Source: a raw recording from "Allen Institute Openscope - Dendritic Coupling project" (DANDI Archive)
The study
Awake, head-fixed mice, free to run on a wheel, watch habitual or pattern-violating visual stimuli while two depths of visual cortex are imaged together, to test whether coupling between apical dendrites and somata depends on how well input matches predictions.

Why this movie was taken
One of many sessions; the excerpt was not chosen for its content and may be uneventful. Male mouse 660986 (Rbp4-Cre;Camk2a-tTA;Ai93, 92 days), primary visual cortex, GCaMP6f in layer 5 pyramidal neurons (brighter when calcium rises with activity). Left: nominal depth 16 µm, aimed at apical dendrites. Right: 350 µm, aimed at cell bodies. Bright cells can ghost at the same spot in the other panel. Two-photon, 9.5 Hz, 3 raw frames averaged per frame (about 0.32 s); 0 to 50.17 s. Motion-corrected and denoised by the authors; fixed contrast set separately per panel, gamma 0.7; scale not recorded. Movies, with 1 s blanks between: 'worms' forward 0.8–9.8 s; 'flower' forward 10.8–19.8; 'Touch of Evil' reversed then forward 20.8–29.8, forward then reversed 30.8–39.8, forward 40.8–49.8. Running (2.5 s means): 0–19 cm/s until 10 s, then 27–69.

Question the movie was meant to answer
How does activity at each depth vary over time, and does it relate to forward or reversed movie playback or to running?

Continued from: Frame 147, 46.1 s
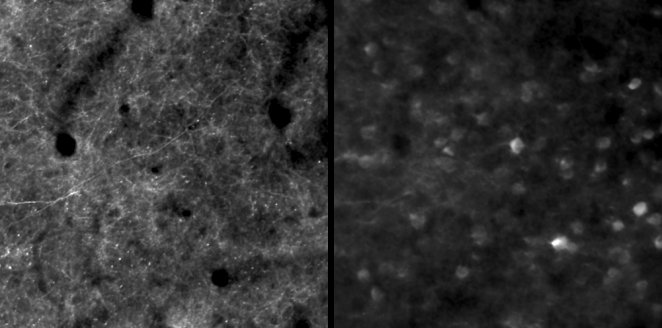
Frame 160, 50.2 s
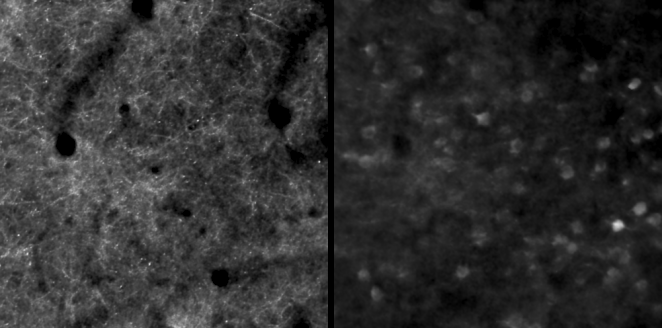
Layer 5 ends the clip with brief tuft events and a separate somatic burst. The central and lower somata decay sharply by 46.7 s, ending their bouts. By 47.3 s short dendrites near the left vessel and at distant edges flare, probably through dendritic or back-propagating spikes in several cells, as one upper-edge soma rises. Most of these dendrites fade by 48.0 s, when a deep process brightens where a superficial one dims; that opposite timing makes a simple ghost less likely.

At 48.9 s three separated somata are strongly active, two with proximal dendrites filled, while the tufts stay quiet. The middle one fades first, the triangular one by 50.2 s, and the lower right one last, suggesting bursts of different length.

An upper dendrite fires by 49.5 s, before the 49.8 s offset, so that did not trigger it. With the clip over, the mesh sinks by 50.2 s to the low level of earlier blanks while the mouse still runs, as expected if the movies supply part of its drive. Across the recording, a diffuse rise follows every movie start, forward or reversed, whereas large tuft waves and somatic bursts recur without a consistent tie to playback direction. These few clips, with running mostly fast, cannot separate direction from content or arousal.

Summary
Layer 5 pyramidal neurons fire from deep somata, while their apical tufts receive input in layer 1 and generate dendritic spikes or carry back-propagating ones. GCaMP6f reported two kinds of activity. First, the fine superficial mesh rose by 10–23% within about 1.7 s of every movie start and was low in most blanks, with a similar rise in the deep background (part of which may be crosstalk). Second, sparse strong events rode on this. Small groups of somata fired in relay, typically for about a second each, with the largest joint peak at 3.2–3.5 s, in the first 2.5 s bin with running. Tufts alternated between lulls (4.4, 20.5, 26.2, 33.8–36.6 s) and brief events filling whole branches: 3.2 s, 6.0–6.6 s, a large arbor at 9.5 s, staggered waves through 'flower' (12.3–19.6 s), and further waves at 22.4, 24.6, 26.8, 31.9–33.1, 37.2, 42.9 and 45.1 s. Most faded within about a second, as expected from short spike bouts, calcium clearance and indicator decay. Several arbors fired more than once (3.5 and 6.0 s; 14.2 and 19.6 s; 33.1 and 45.1 s). No dendrite was traced anatomically to its soma, but tuft branches that fired with a soma tended to lie about half a field width away in one consistent direction. Many may therefore be slanted soma–tuft pairs, and somata near one side would have their tufts out of view.

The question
The movie answers partly. It clearly shows how activity varies: a diffuse signal follows movie starts, while somata fire in rotation and tufts in episodic waves. Strong somatic bursts often came with branches at the expected offset (9.5, 14.2, 19.6, 33.1, 45.1 s), but others did not (5.0, 28.4, 49.2 s). Visual stimulation is related to activity; playback direction is not shown to be. The reversed start raised the mesh by about 15%, within the 10–23% of the four forward starts, and large tuft waves occurred in forward playback (9.5, 17.7, 42.9, 45.1 s) and in probably reversed playback (22.4 and 37.2 s, if each clip switches midway). Only 'Touch of Evil' was reversed, with too few presentations. Running is unresolved. The strongest activity coincided with a first run averaging 19 cm/s, yet faster running later brought no greater activity, and the mesh fell in blanks while the mouse ran. The onset rise also appeared in this mouse when it stood still on another day, so running is not needed for it. In other V1 work, visual stimulation and locomotion both raised tuft calcium without changing soma–tuft coupling (PMC6974354).

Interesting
1. Somata and co-active tuft branches showed a consistent spatial offset, and the same offset appeared in two other recordings of this mouse. Slanted apical dendrites or a tilted imaging axis would explain it. One lower soma lit with the same thick dendrite at its two strongest bursts (33.1 and 45.4 s) but not at weaker ones (13.6, 28.4 s), as expected if larger bursts reach the tuft more often. The offset is measured; individual pairings are a guess. A depth stack tracing the trunks would test it.

2. A lower right soma and a beaded superficial process, probably an axon, rose together at 28.1, 30.3 and 40.4 s, the last two just after movie offsets. The soma then decayed over 4–5 s, far more slowly than its neighbours. The co-activity is clear; whether they are one cell, and whether it prefers offsets, is uncertain. Many more offsets and a filled-cell reconstruction would separate these.

3. Dendrites that were active together faded at different times (10.1, 43.5–44.2, 45.8 s), often with the thick branch last. Surface-to-volume ratio, local spikes or separate cells could explain this. The order is visible, the mechanism uncertain. Sparse labelling with fast volumetric imaging of soma, trunk and tuft, plus measured branch diameters, would test it.

